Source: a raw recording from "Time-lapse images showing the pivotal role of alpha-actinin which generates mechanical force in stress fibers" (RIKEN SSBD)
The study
The authors reduce the actin crosslinker alpha-actinin in mouse C2C12 myoblasts with an shRNA against all four isoforms (a knockdown, not a knockout) and compare them with cells expressing a non-targeting shRNA. The collection holds confocal movies of stress fibers, FRAP of GFP-actin, and 4-hour migration movies on fibronectin-coated glass or 2.3 kPa polyacrylamide gel.

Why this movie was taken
It is one of several recordings for a single-cell migration assay, here knockdown cells seeded sparsely on the soft gel and grown overnight. Grey is phase contrast (37 C, 5% CO2), with no fluorescence, so alpha-actinin and actin are not labelled. Single panel, 0.441 µm per pixel, field 353 x 265 µm; 25 frames, 10 min apart, 0 to 240 min. No stimulus or drug is recorded. One of 7 focal planes (2 µm apart) is shown per frame; the chosen plane changes at frame 7 (60 min), so a step in focus or halo there comes from processing. Contrast is fixed, bright halos may clip, and drift and background are uncorrected. A brightness change across the whole field is probably instrumental, and stationary blurred rings or shading are probably optical or out-of-focus material (both inferred).

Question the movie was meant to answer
How do the shape and position of alpha-actinin knockdown cells on a soft gel change, if at all, over 4 hours?

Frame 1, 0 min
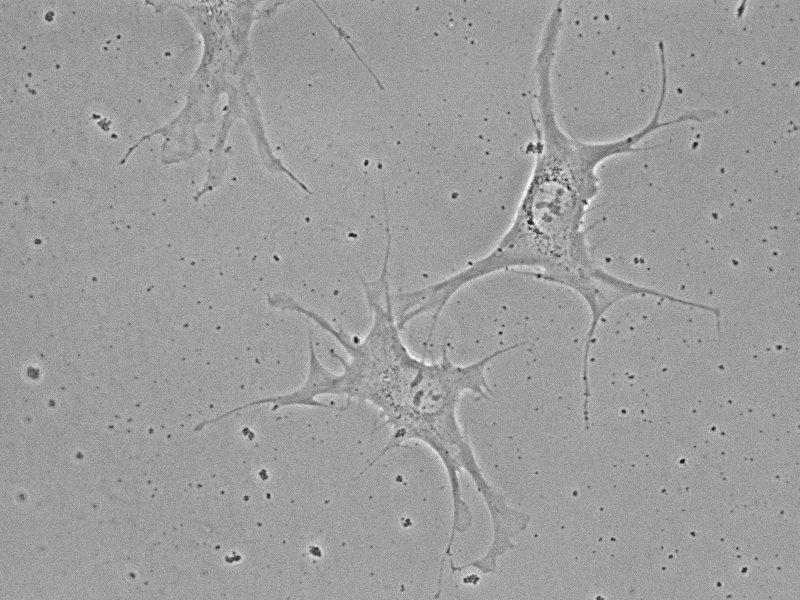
These are mouse C2C12 myoblasts, muscle precursors that crawl by coupling actin assembly to adhesion. Actin polymerization pushes the edge outward, integrin adhesions grip the substrate, and myosin II pulls on actin bundles to haul the body forward and detach the rear. Alpha-actinin normally crosslinks those bundles and helps tie them to adhesions. Here it is depleted but probably not absent, and the 2.3 kPa gel yields under traction far more than glass does. The movie asks whether such cells still reshape and travel over 4 hours; the comparison with control cells lies in other recordings.

At the start, two whole cells and part of a third are attached and spread, each extending several long, branched arms with no single clear front. Some arms end in thin, flat fans, probably lamellipodia, while others taper to threads, one of them beaded, that could be retraction fibres left by earlier withdrawal. The edges bow inward between arms, as expected if tension persists between anchored tips, though phase contrast shows neither force nor stress fibers. Nuclei with dark nucleoli sit amid granular cytoplasm, and neither cell is rounded for division. One arm of the upper cell reaches its neighbour, so contact may influence both; a single frame cannot show which arms are growing.

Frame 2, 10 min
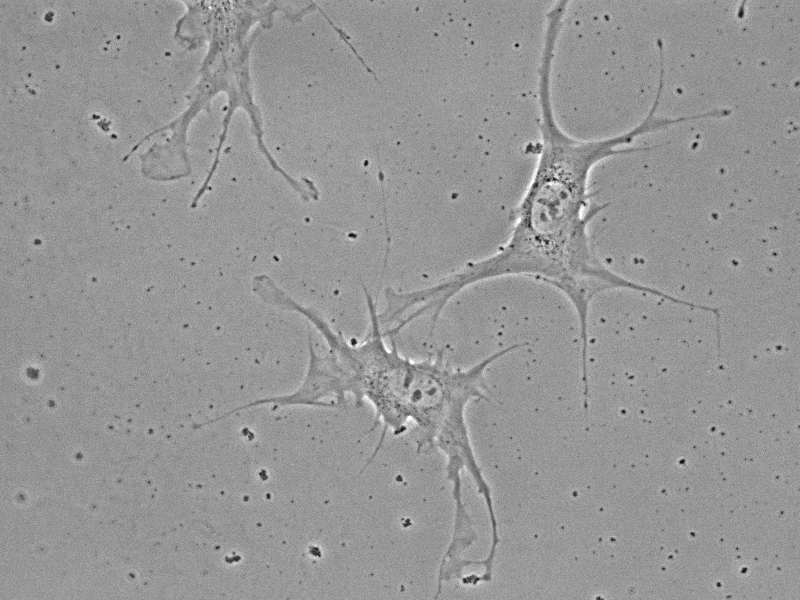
Both whole cells reshape their arms within ten minutes while their bodies stay almost in place, so protrusion and withdrawal are running in parallel without yet adding up to travel. The lower cell has pulled in the broad base of its upper arm. It leaves a fine, beaded thread still fixed to the gel, which supports the earlier retraction-fibre reading, at least for this thread. The same cell pushes its upper-left arm outward by several micrometres behind a rounded, flat tip, probably driven by branched actin assembly. Of its two lower arms, one has collapsed from a fan to a narrow strand while the other has spread a thin sheet, and the body margin between arms has drawn in.

The partly visible third cell has enlarged one fan while a neighbouring arm thinned. The upper cell changes least, mainly narrowing some arms. Withdrawal beside its contacting arm could be contact-induced, but withdrawal also occurs elsewhere. Membrane and actin are evidently still remodelled quickly despite the knockdown; whether more slowly than in controls cannot be judged here.

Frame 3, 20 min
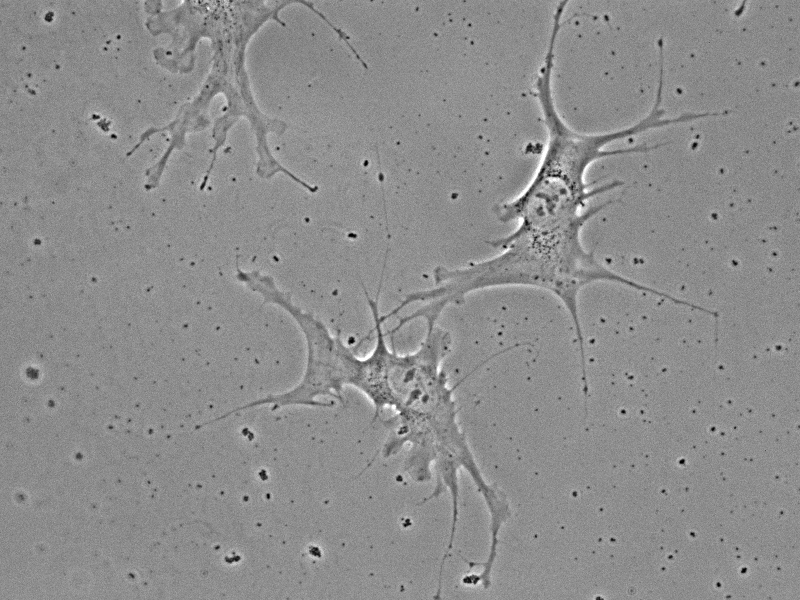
All three cells keep exchanging one protrusion for another, and the balance now shifts toward spreading sheets, still with little movement of the nuclei. The lower cell fills the gap between its two left arms with a broad lamella, advances its upper-left tip by several micrometres and opens lobes beneath the body. At the same time its right arm collapses to a thread that keeps the old path, another likely retraction fibre. Its two lower arms swap roles: the sheet on one narrows to a strand while a fan opens along the other. These sites may compete for actin and membrane, keeping any one front from lasting.

The upper cell, quietest before, puts out new protrusions on both flanks. The fan on its contacting arm pulls back by about 20 µm, yet fine branches stay attached. Nearby, the lower cell's new margin meets another branch, so contact does not simply cause withdrawal. The third cell also replaces a fan with narrow arms while new lobes spread elsewhere.

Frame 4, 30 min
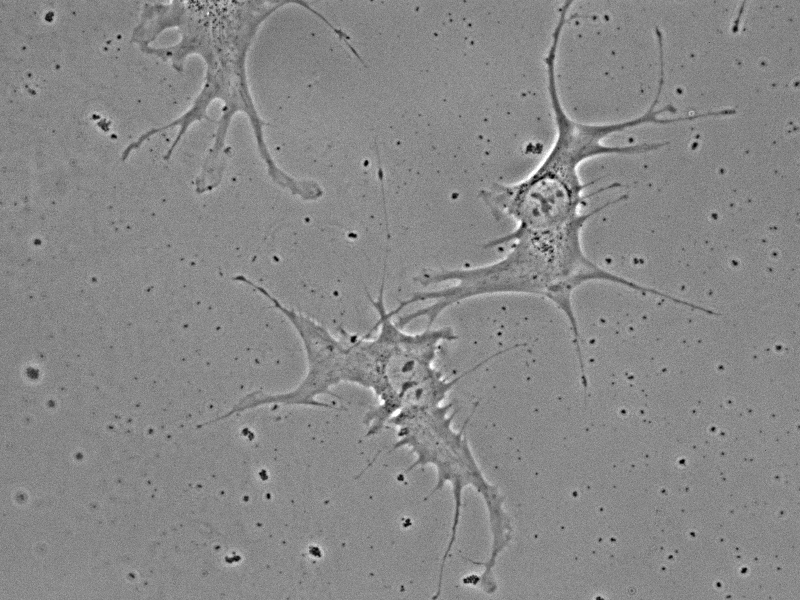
The cells are re-spreading along arms that had thinned, so a narrowed arm can remain anchored and be used again. In the third cell, two thread-like tips become flat, rounded fans at almost the same spots, and its left lobes merge into a sheet around a gap. The lower cell likewise rounds out the tip of one lower arm. Surviving adhesions probably give new actin assembly a foothold there, though phase contrast cannot show them.

Elsewhere the lower cell withdraws: the lobes beneath its body shrink to a scalloped margin with short spikes, probably retraction fibres where the edge pulls back between anchored points. Its upper-left tip narrows to a strand, so that advance did not last. Meanwhile its upper margin spreads beneath or alongside the neighbour's branches.

The upper cell extends one finger of its contacting arm by roughly 8 µm and opens a flank fan, which again argues against simple contact-induced withdrawal. Both visible nuclei barely move.

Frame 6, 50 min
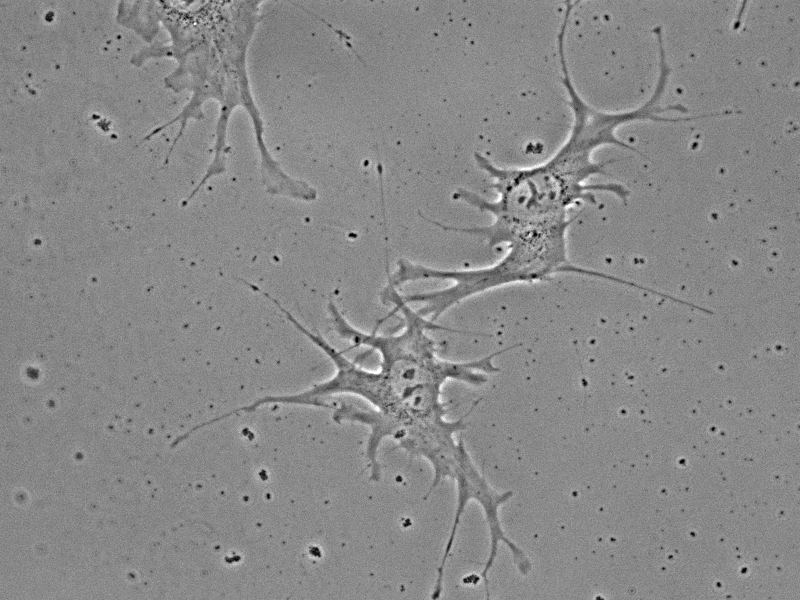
The cells now give up two long anchorages, and the upper cell's body moves. Its downward arm survives to 40 min but is gone by 50 min, leaving a faint thread and a dark bead still on the gel; adhesions there probably failed under myosin-driven pull. Over the interval its nucleus shifts about 6 µm, away from the lost arm and toward a flank extending three fingers. Release may have unbalanced opposing pulls, but the fingers were already growing by 40 min, so cause is unproven. The third cell likewise withdraws an arm to a thread, and its nucleus edges into view.

The lower cell loses the sheet between its left arms as a gap opens beside a new finger, yet advances its lower-left tip by roughly 13 µm. It also spreads a forked protrusion along the thread left by its collapsed right arm, strengthening the idea that retraction fibres guide re-spreading. Its nucleus moves only a few micrometres.

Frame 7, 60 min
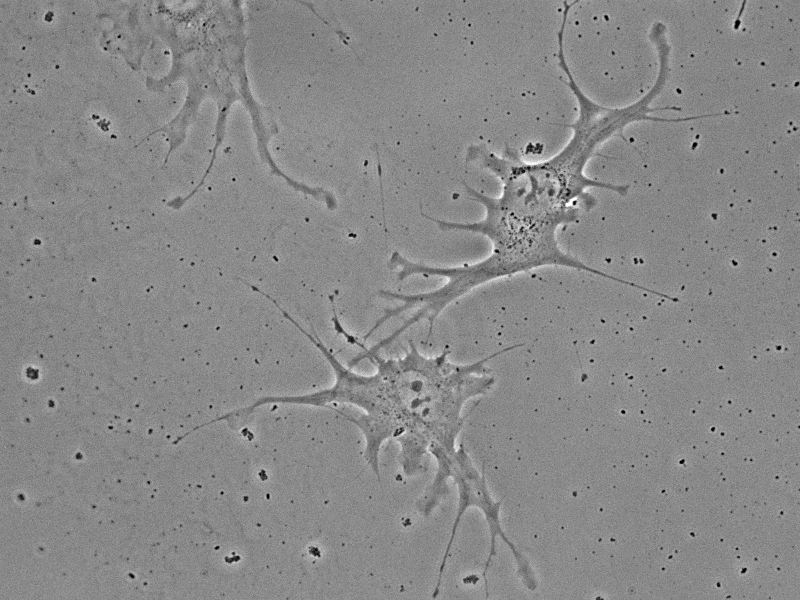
The lower cell has dropped its upward anchorage, and its body recoils. Its forward arm beneath the neighbour's branches is gone; the upper margin is now scalloped with short spikes, and the long fibre above is left on the gel, disconnected. The adjacent finger collapses to a beaded thread. The nucleus shifts about 6-7 µm away from the lost arm, its largest step so far, repeating the pairing of release and body shift seen in the upper cell. That fits unbalanced traction, though cause remains inferred. The cell meanwhile broadens its right fork into a sheet and opens lobes beneath the body, away from the withdrawal.

The neighbour's crossing strand stays stretched to the lower cell's left side, probably exposed rather than newly grown. The upper cell enlarges an upper-left fan, rounds out an upper arm tip and shortens its lower-right arm. The third cell advances its longest arm by roughly 10 µm. The focal plane changes here, so altered texture and faint edges are not evidence of thinning.

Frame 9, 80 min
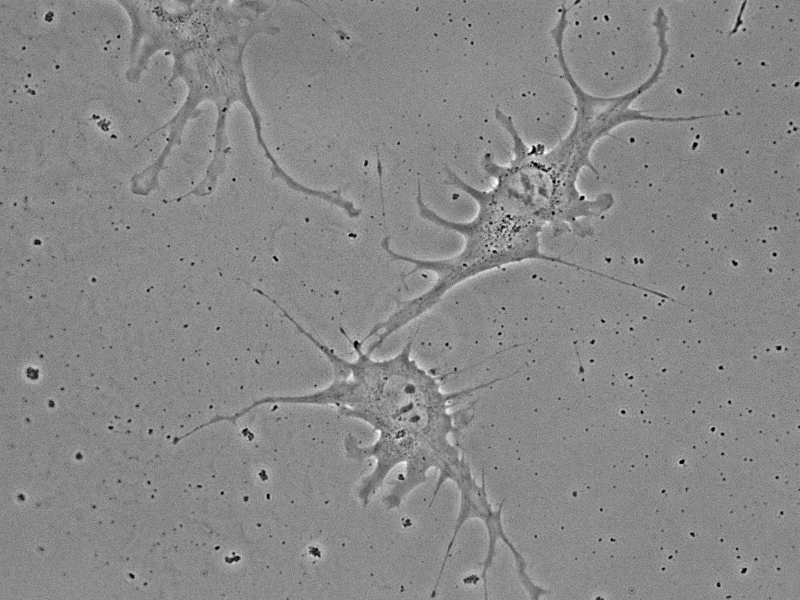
The lower cell abandons the right-hand sheet it had just broadened. By 70 min its margin has snapped back to a bright, scalloped edge, leaving long, straight threads that persist at 80 min, as expected of retraction fibres at sites still anchored. Its nucleus shifts only about 3-4 µm away from that side, less than after the upward arm's release, so losing one protrusion need not move the body far. The lobes beneath the body lengthen meanwhile, and small ones reopen below the threads.

The upper cell gathers its branching contact arm into one thicker cable still touching the neighbour, so prolonged contact has not made it withdraw. Tension probably zips the branches together. Its left fingers extend and curve upward, and a right-flank fan spreads.

In the third cell, the middle arm tip collapses to a thread by 70 min, then a fan advances back along it, further support for guided re-spreading. Its longest arm gains another 10 µm or so. Remodelling still outpaces net travel.

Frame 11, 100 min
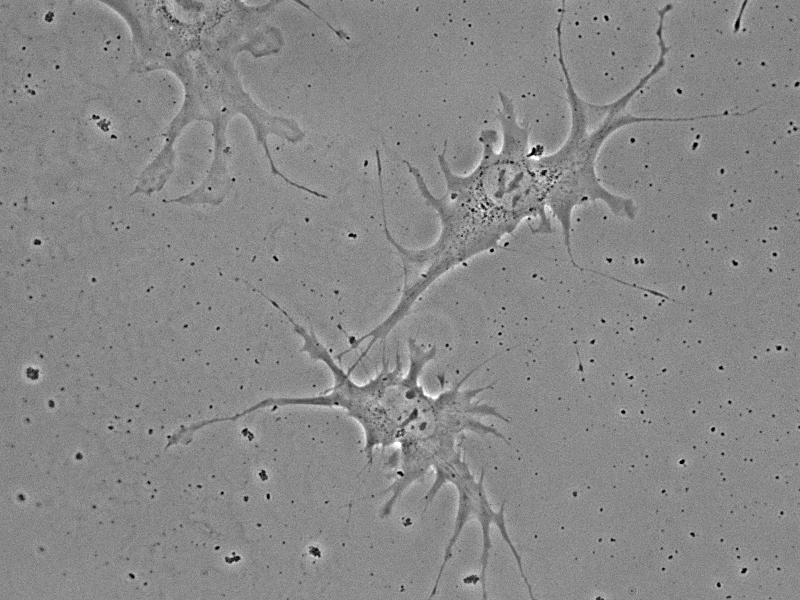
The upper cell now makes its largest shift: its nucleus moves roughly 9 µm toward its fingered left flank. By 90 min its margin has withdrawn from the lower-right thread, leaving it on the gel, so this is another pairing of release and body movement away from the lost anchor. By 100 min, a new protrusion from the right flank has apparently rejoined that thread. A left finger also lines up with the fibre apparently left by the lower cell, so old fibres may guide a neighbour as well as their maker. The contacting arm stays attached through thin strands, stretched while the lower cell's margin recedes.

The lower cell pulls in its upper margin by 90 min, then sends a forked protrusion from it, and fingers reoccupy its abandoned right side. A flat lobe spreads along its thinned upper-left arm, while the lower arms narrow. Its nucleus moves only 3-4 µm. The third cell reverses its longest arm's advance by roughly 16 µm, but opens a fan nearer the body.

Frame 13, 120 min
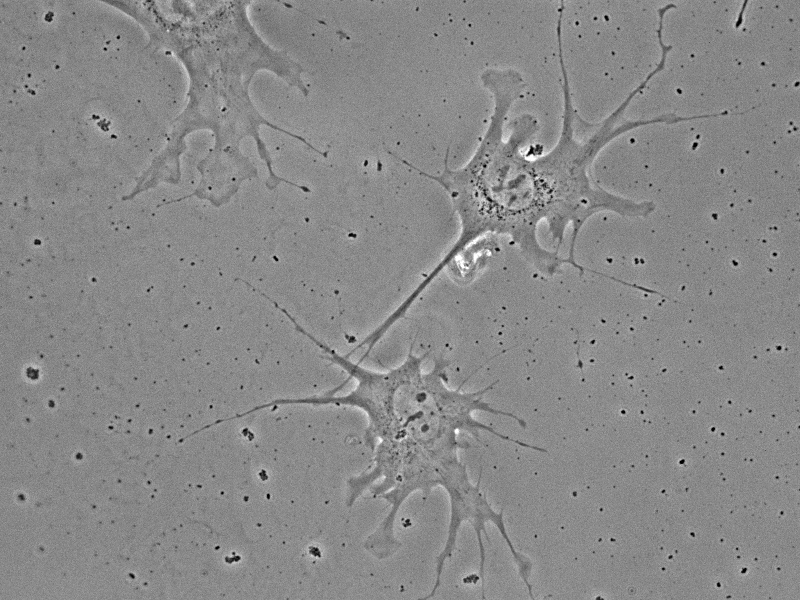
The upper cell exchanges its left flank for new fronts elsewhere, yet its nucleus ends within a few micrometres of its start. By 110 min it drops the finger lined up with the old fibre, leaving dark remnants on the gel, so any guidance there was brief. Loss of that anchorage without clear recoil weakens the link between release and body movement. The contacting arm narrows to a straight cable still joined to its neighbour, probably under tension. Meanwhile the upper and lower-right fans each advance by roughly 11 µm, and a flank lobe spreads to the retained thread. Dark granules gather around the nucleus. A bright, folded structure appears beside the cable by 120 min; it could be ruffled or blebbing membrane, or settled debris.

The lower cell thins both left arms but extends a fan beneath its body by about 20 µm and a right finger by about 18 µm. The third cell's flank fan becomes a tapered arm, while its longest arm shortens further.

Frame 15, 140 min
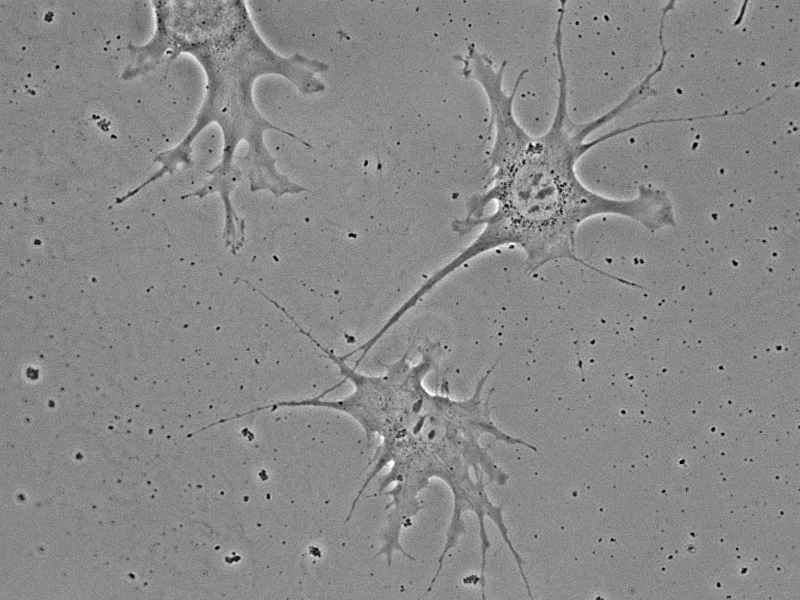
The upper cell now makes its largest shift: its nucleus moves roughly 11 µm away from the left flank, mostly by 130 min, when the last left finger has already gone. Meanwhile its right-flank fan advances by roughly 10 µm. Release and forward pull probably combine here. The arm to the neighbour stays attached and bends, so that contact does not stop the body. The cell also withdraws its lower lobe to a scalloped margin but keeps the retained thread, and by 140 min ruffled lobes reopen on the vacated flank. The bright folded structure is gone by 130 min without trace, making loose debris more likely than membrane.

The third cell loses its upper-left margin as its nucleus comes further into view, then opens a lobe there. Although more of the nucleus is exposed, it shows only mottled texture and no longer the large dark nucleolus that was plain at 110 min. Nucleoli dissolving in prophase would look like this, though part of the nucleus is still out of view. Its broad middle fan narrows into a ragged arm reaching about 20 µm farther, while the arm beside it widens.

The lower cell frays the fan beneath its body and spreads a sheet between its right fingers, but its nucleus moves only about 4 µm.

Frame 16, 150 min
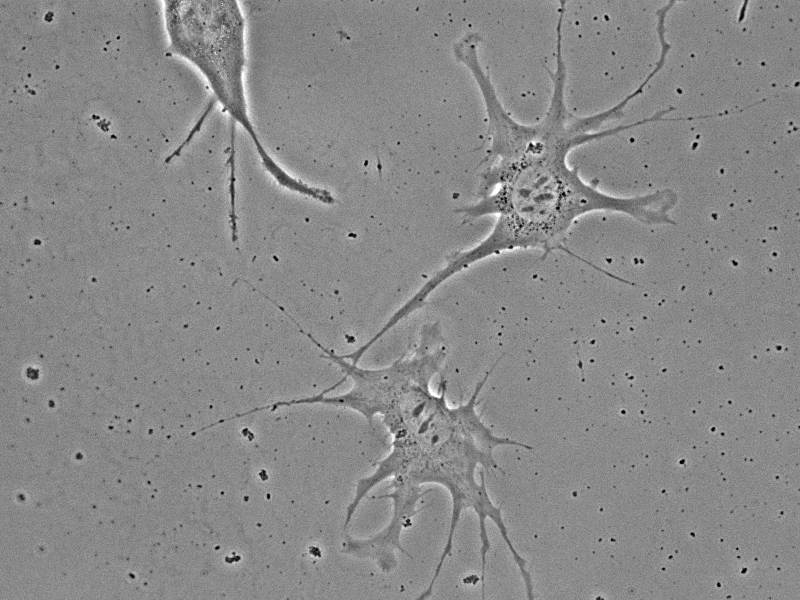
The third cell abruptly gives up most of its spread area, the most complete withdrawal so far. Both side fans disappear, its left arm shortens by roughly 30 µm, and its margin becomes a smooth, bright-haloed taper, suggesting that the cell has thickened as it pulled in. Two dark, ragged strands remain below, while the third arm narrows to a thick, curved process whose tip lies about 12 µm beyond the former fan. Widespread adhesion release under myosin-driven contraction probably explains this. Mitotic entry is a good candidate for the trigger: the visible nucleolus faded before the arms gave way, nucleolar factors are among the first proteins to leave chromatin in prophase (PMC8823707), and adhesions are dismantled at mitotic entry (PMC9106588). It is unproven, since no chromosomes are resolved and the cell lies partly out of view.

The other cells do not share this collapse, so a field-wide disturbance is unlikely. The upper cell loses its left lobes and thickens one arm along an upper-right thread, while its contact cable thickens. The lower cell rounds its frayed lower-left arm into a fan and advances its upper protrusion by about 8 µm, but withdraws the sheet between its right fingers. Both nuclei barely move.

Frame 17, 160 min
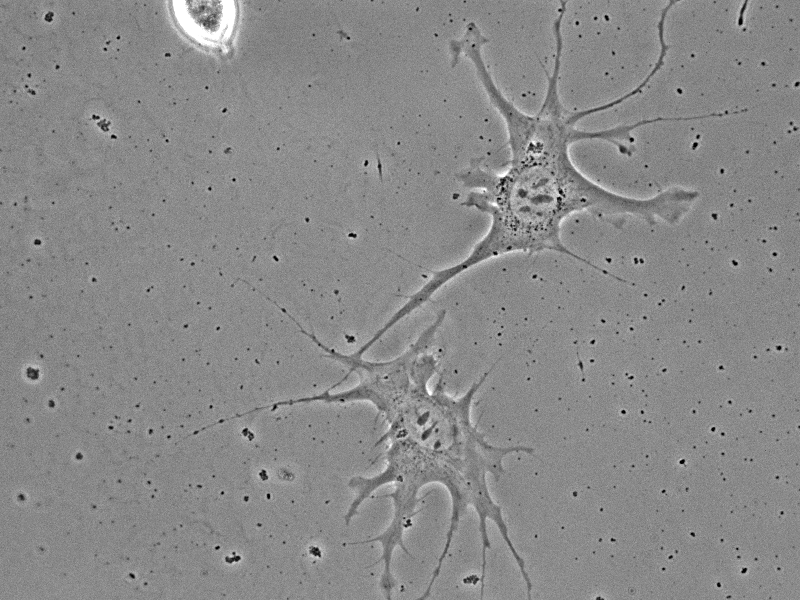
The third cell completes the withdrawal begun ten minutes earlier and rounds up. All its visible arms are gone, including one whose tip is pulled in by roughly 85 µm, and the visible body is compact with a bright phase halo, as expected of a thick cell. The two ragged strands vanish too, so they were probably still retractable cell material. Mitosis is now the leading explanation: adhesion disassembly and a contractile cortex would round the cell soon after its nucleolus faded. Detachment could look similar, since interphase cells that lose adhesion round by much the same cortical remodelling (PMC10165398), and death is not excluded; neither chromosomes nor division is visible.

The neighbours stay spread. The upper cell advances its right-flank fan by about 10 µm and reopens lobes on the left, while thinning its upper-right arms; its nucleus barely moves. Fine side threads emerge from its contact cable, which remains attached. The lower cell collapses its newly rounded lower-left fan to spiky strands, though that arm's tip reaches about 10 µm farther, and widens the adjacent arm. Its nucleus moves nearly 4 µm away from the neighbour and toward these lower arms, which may be pulling the body after them.

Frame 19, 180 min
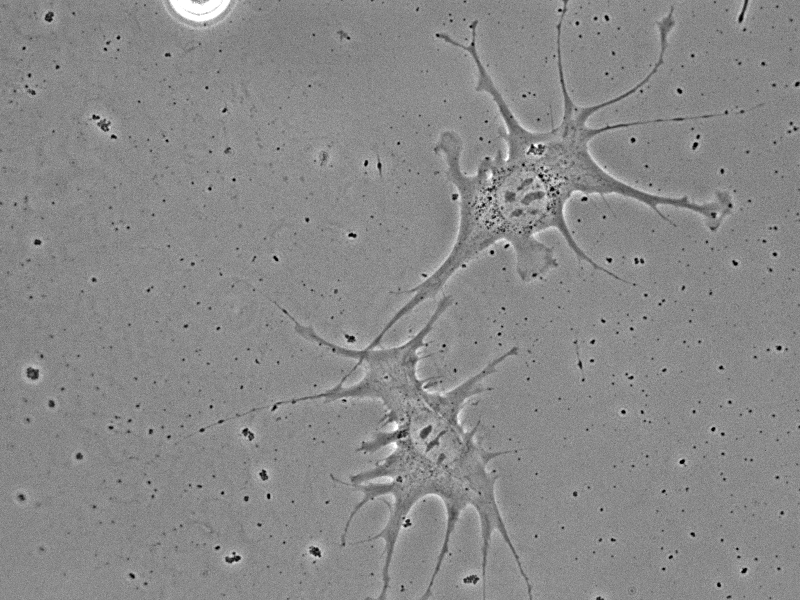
The third cell finishes rounding: its irregular lower edge becomes a smooth, bright-haloed arc by 170 min, then draws about 5 µm further out of view. Uniform cortical contraction would produce that outline. It keeps mitosis plausible, but detachment or death is not excluded, since no chromosomes or division can be seen.

The upper cell redirects protrusion. Its ragged left lobes enlarge by 170 min, then resolve into one round-tipped finger, and its nucleus shifts about 4-5 µm toward that flank. From a lower margin bearing only short spikes at 170 min, it spreads a flat lobe nearly 20 µm long within ten minutes, probably by branched actin assembly. It also thickens the retained thread into a tapered arm, again favouring re-spreading along old fibres, and carries its right arm about 15 µm farther as the fan narrows.

The lower cell's nucleus moves a further 5-6 µm away from its neighbour, almost all by 170 min, so it has now travelled about 11 µm in one direction since 140 min, its longest sustained run. Meanwhile the cell withdraws an upper lobe to comb-like spikes on the side it is leaving, thins its right fork, thickens an upper-right finger and opens left lobes. Rear withdrawal with anchored lower arms would carry the body this way, though force is not seen. The contact cable holds.

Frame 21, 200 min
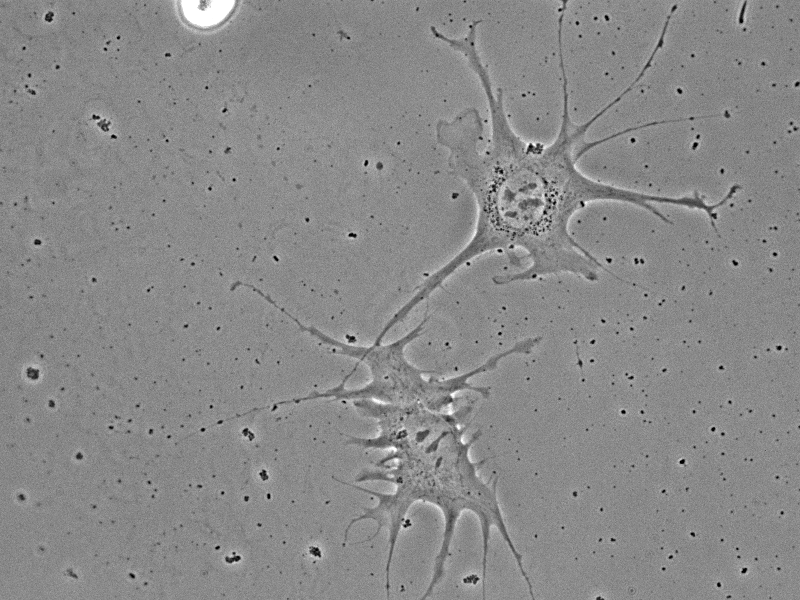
The upper cell broadens its fronts on two sides while its nucleus barely moves. Its lower lobe spreads toward the retained arm, enclosing a gap by 190 min that fills by 200 min; the sheet now spans roughly 45 µm, and the arm beyond it thins back to a thread. Probably membrane and actin have shifted into the sheet. The left finger widens into a lamella, mostly after 190 min, while the right fan collapses to strands. The contact cable straightens and holds.

The lower cell withdraws its upper lobe beside that cable by roughly 14 µm but pushes its upper-right finger about 11 µm farther behind a flat tip, and thickens the upper-left thread to its end. Bright indentations appear above its nucleus, probably folding or local contraction; the intact nucleus and nucleoli argue against division.

The third cell stays round, retreating then shifting back into view, as a weakly anchored cell would. A dark patch inside it might be chromosomes or lensing, so mitosis remains unproven.

